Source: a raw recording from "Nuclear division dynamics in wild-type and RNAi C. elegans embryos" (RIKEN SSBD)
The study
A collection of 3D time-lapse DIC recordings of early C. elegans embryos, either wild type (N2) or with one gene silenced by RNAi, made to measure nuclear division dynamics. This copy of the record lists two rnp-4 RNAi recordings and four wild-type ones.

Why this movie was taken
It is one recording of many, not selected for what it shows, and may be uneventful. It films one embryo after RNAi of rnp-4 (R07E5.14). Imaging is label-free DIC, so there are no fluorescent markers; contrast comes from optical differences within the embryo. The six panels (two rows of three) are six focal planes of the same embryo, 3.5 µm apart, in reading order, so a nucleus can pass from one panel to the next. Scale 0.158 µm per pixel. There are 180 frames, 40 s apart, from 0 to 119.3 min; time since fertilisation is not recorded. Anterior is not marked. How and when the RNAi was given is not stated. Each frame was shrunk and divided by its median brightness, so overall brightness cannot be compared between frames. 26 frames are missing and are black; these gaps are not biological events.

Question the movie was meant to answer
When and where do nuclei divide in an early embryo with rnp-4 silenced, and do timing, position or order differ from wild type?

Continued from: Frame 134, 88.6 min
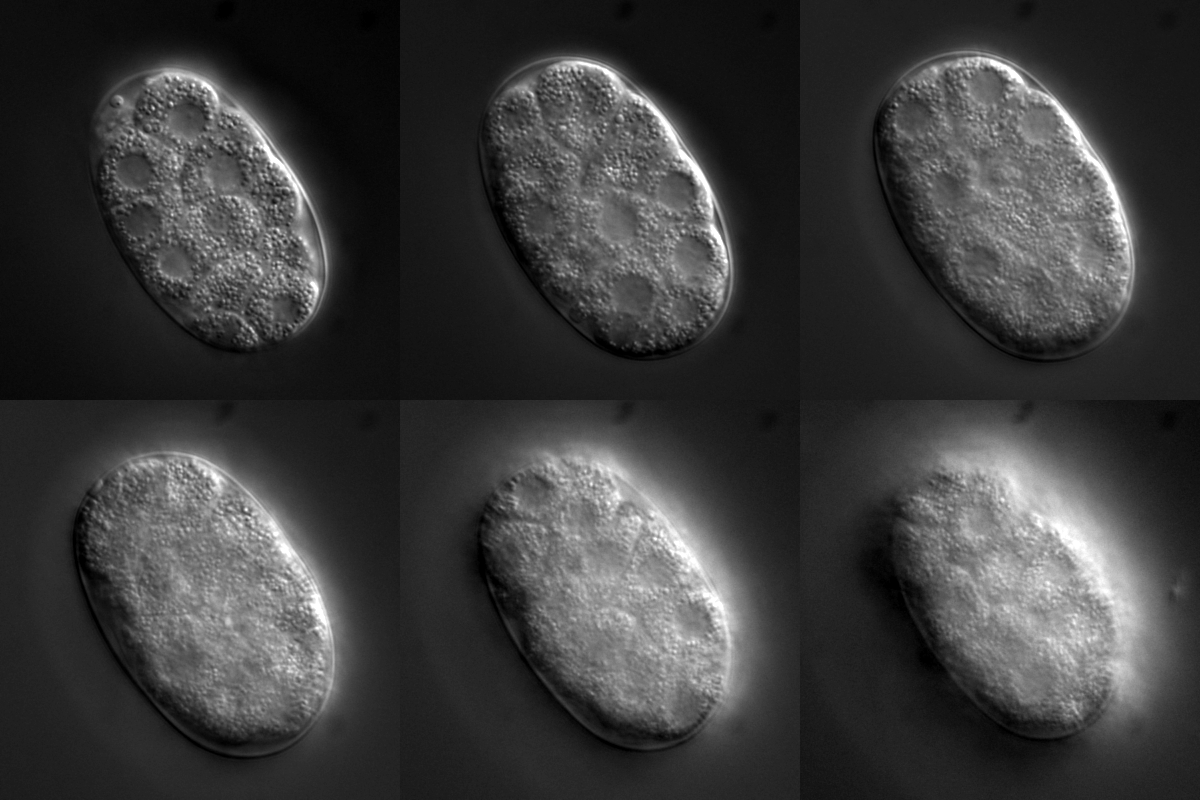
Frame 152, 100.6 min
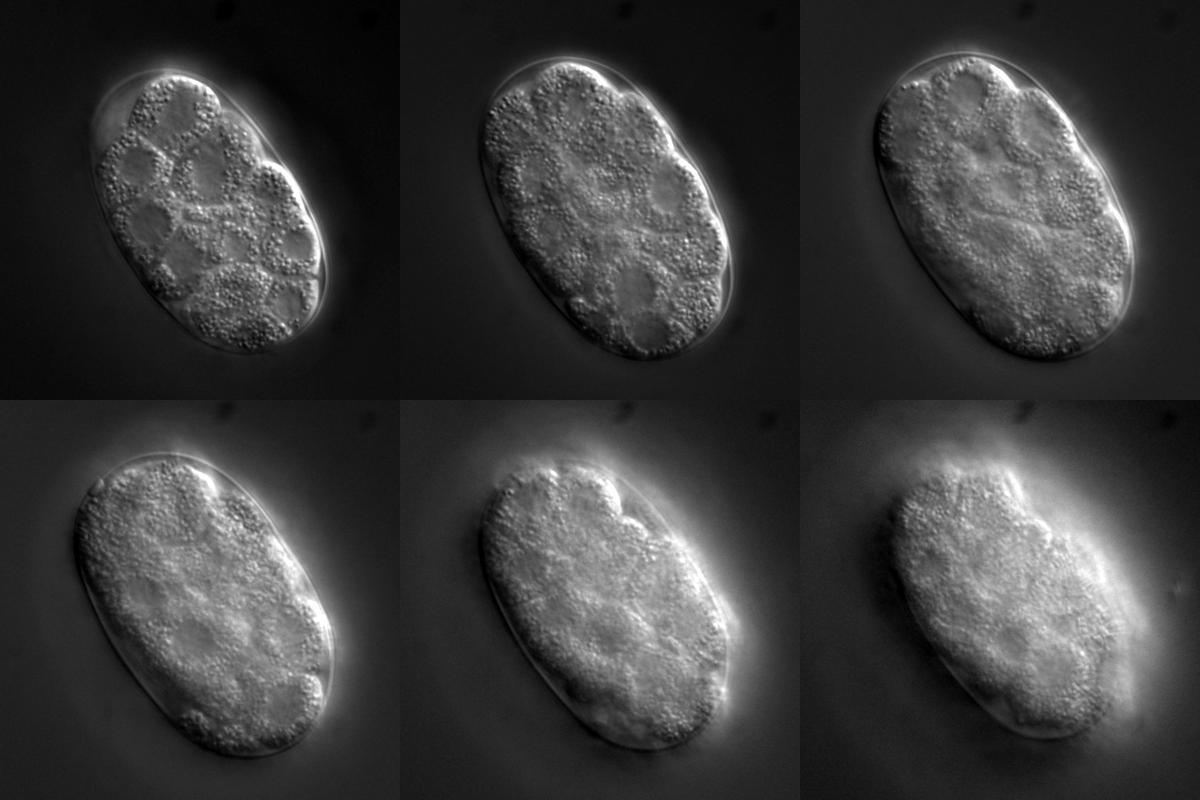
The AB cells spend most of this interval in interphase and are probably just entering mitosis at its end, while C's descendants divide ahead of them. In the uppermost plane, most AB nuclei remain sharp, granule-free discs through 98.6 min. By 100.6 min several outlines look irregular or less distinct, and the anterior gap and a new surface notch open as cells round up. This comes about 27 min after the last AB breakdown, compared with about 20 and 15 min for earlier rounds, so the cycle keeps lengthening as expected in wild type.

The large mid-embryo nucleus spanning the upper two planes, which can be followed continuously from C's inner daughter, persists to about 92.6 min, is lost by about 94.6 min, and is replaced by a boundary across that region by 98.6 min. This daughter, Ca, has therefore probably divided, about 25 min after C did.

Both E daughters stay in interphase. The more anterior nucleus, probably Ea, shifts about 3–4 µm from the ventral side toward the embryo's interior, whereas six AB nuclei that could be followed over much of this time moved about 2 µm or less in either direction. This fits the start of Ea ingression, which opens gastrulation in wild type, though only the nucleus is followed. A deep cleft between anterior cells also grows in the lower planes. I see no clear rnp-4 RNAi effect.

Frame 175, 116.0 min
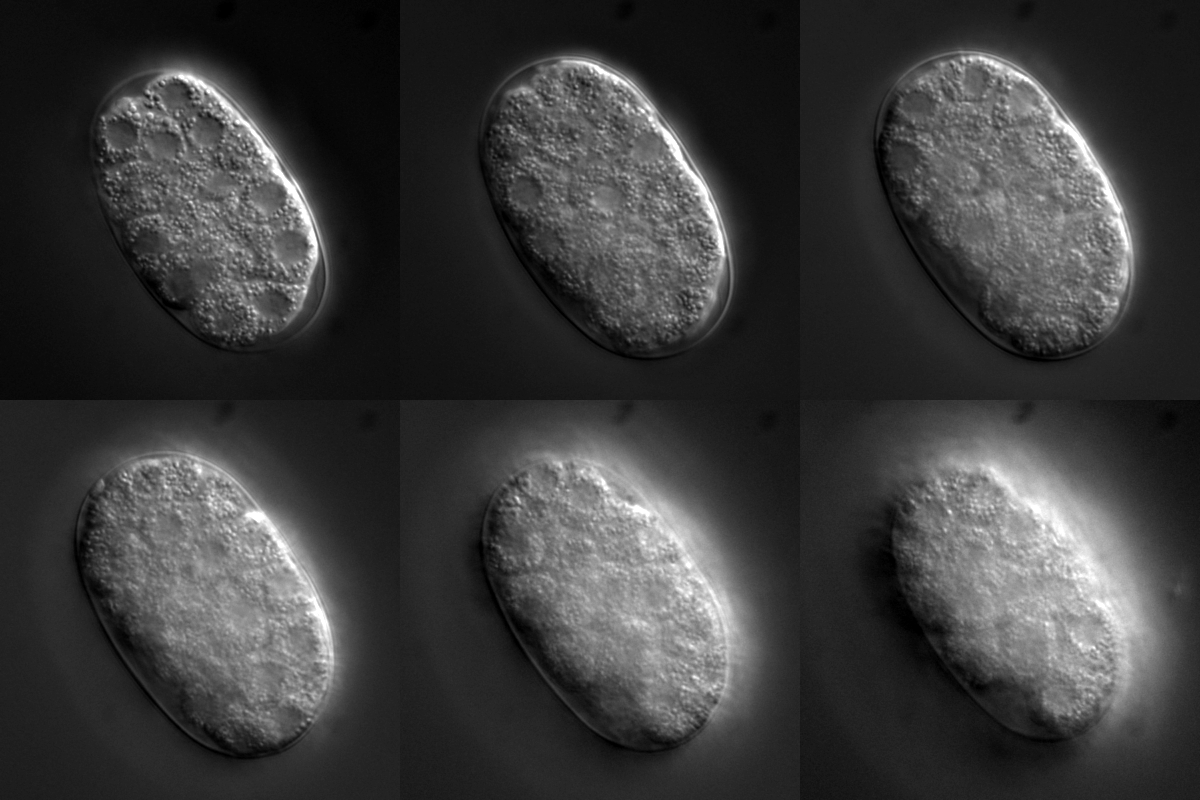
The AB cells have probably completed another round, which would take them from about 16 to 32, while the two E daughters sink inward and divide later. In the uppermost plane, the big anterior nuclei are lost by 103.3 min. Smaller ones reappear from about 106–108 min and are round, granule-free discs by 116.0 min, more closely spaced than before. This confirms the suspected mitotic entry at 100.6 min. Smaller nuclei fit cleavage without growth. Not every daughter can be counted.

The E-daughter nuclei, followed from soon after E's division, outlast the AB breakdown. By 104–106 min Ea's lies about 6–7 µm farther from the ventral side than at 77 min, and Ep's has moved inward by a similar distance. From about 104 to 111 min a pocket opens between the ventral-posterior cells and the eggshell. Together these indicate ingression of the gut precursors, which in wild type constrict their outer surfaces with actomyosin; no motor is visible here.

Ea's disc is lost at about 108 min and Ep's fades by about 112 min, so both probably enter mitosis after about 46–50 min, a long cycle like the roughly 42 min of wild type (PMC4152275). Loss of focus is possible. A nucleus at the posterior pole, P4 or D, stays clear to about 110 min.

The surface smooths and the deep anterior cleft shallows. rnp-4 RNAi shows no clear effect on division order.

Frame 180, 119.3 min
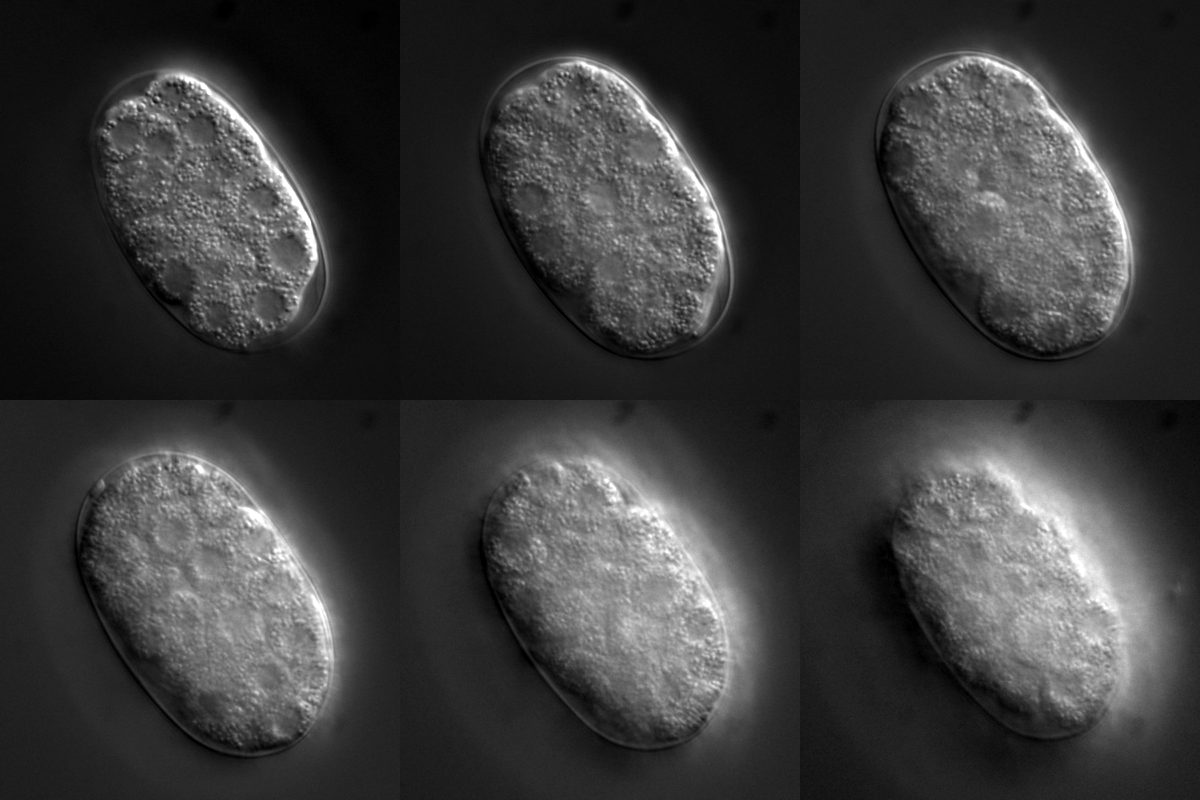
Most AB-derived cells remain in interphase, only about 16 min after their last breakdown, which fits the lengthening cycle. In the uppermost plane the clustered anterior nuclei and several along one side stay round and granule-free to 119.3 min. A few others fade there, including one at the anterior pole, while a clear disc emerges one plane down in the posterior half. Nuclear movement through the cell could explain some of these changes, but mitosis in individual cells cannot be excluded.

A notch sharpens on one posterior flank in the second and third planes, probably through cell rounding or rearrangement; division or ingression is not established. A refractile patch near the embryo's centre stands out a little more at the end, but it was already there at about 116 min and is little brighter than other granule clusters, so I cannot call it a polar body.

The recording ends with no clear rnp-4 RNAi effect on division order, positions or approximate timing. Knockdown strength is unknown, and subtle delays would need tracked nuclei compared with the wild-type recordings.

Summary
The early embryo divides without growing, and inherited polarity gives its lineages different clocks. The pronuclei met posteriorly by 4.0 min, their envelopes broke down between about 7.3 and 8.7 min, and cytokinesis by 10.7 min made a larger AB and a smaller P1. A small body fixed at the opposite tip of the eggshell from 4.0 min to the end, probably the first polar body, supports that axis. AB cleaved from about 24.7 min, then P1 by 28.7 min, giving ABa, ABp, EMS and P2. ABa and ABp entered mitosis at 38 min, EMS cleaved by 44.7 min, and P2 divided unequally by 47.3 min. Four AB cells entered mitosis near 53 min, E and MS probably near 60–62, C divided at about 67–69, eight AB cells entered mitosis near 73, and P3 divided at about 75–77 min. The MS daughters probably divided near 83–87 min and the inner C daughter near 94. Another AB round began at about 101–103 min. The two E daughters stayed in interphase far longer, shifted inward as in gastrulation, and probably entered mitosis at about 108–112 min. Between divisions, nuclei refilled and cells spread together; during mitosis they rounded and clefts opened. In wild type, PAR polarity and cell contacts guide this pattern.

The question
The movie answers partly. It shows when and roughly where divisions occur: 10.7 min for the zygote, 24.7–28.7 for AB and P1, 38.0–47.3 for the next round, 52.0–55.3, 72.0–73.3 and 101–103 for later AB rounds, 67–69 for C and 75–77 for P3. Order, unequal daughter sizes and cell arrangement match what is known of wild type. Against two wild-type recordings of the same set, a coarse count of visible nuclei drops at similar intervals: about 19 then 27 min here, 18–19 then 25–31 min in wild type. I therefore see no clear rnp-4 effect. MS and E divisions are less certain because their nuclei lie in blurred planes, and P3's cleavage fell in a recording gap. One embryo, with knockdown strength and temperature unstated, cannot exclude modest delays; nuclei tracked one by one in all the recordings are needed.

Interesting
1. Successive AB envelope breakdowns come about 15, 15, 20 and 27 min apart. Progressive lengthening resembles wild type and may reflect a rising nucleus-to-cytoplasm ratio; in other embryos AB cycle time scales with cell volume (PMC4309120). I am fairly sure of the trend, less of exact values. Tracking labelled histones in several wild-type and RNAi embryos, or changing cell volume, would test it.

2. At 40.7 min, the ABa–ABp boundary lies farther posterior in deeper planes. This could be the chiral cortical flow that skews these cells by about 20° in wild type (PMC7394549), or whole-embryo roll. Confidence is moderate for the skew and low for its cause. Known focal order, plus labelled myosin and spindles, would separate these.

3. The two E-daughter nuclei stay in interphase for about 46–50 min, roughly twice as long as those of the MS daughters, and shift 6–7 µm from the ventral side toward the interior while a pocket opens beneath the ventral eggshell. This looks like normal gut-precursor ingression with its wild-type long cycle (about 42 min, PMC4152275); the slightly longer time could be temperature, uncertain end points or a mild RNAi delay. Confidence is fairly high for the long interphase, moderate for ingression and low for any delay. A membrane marker and a gut reporter in matched wild-type and RNAi embryos would test it.

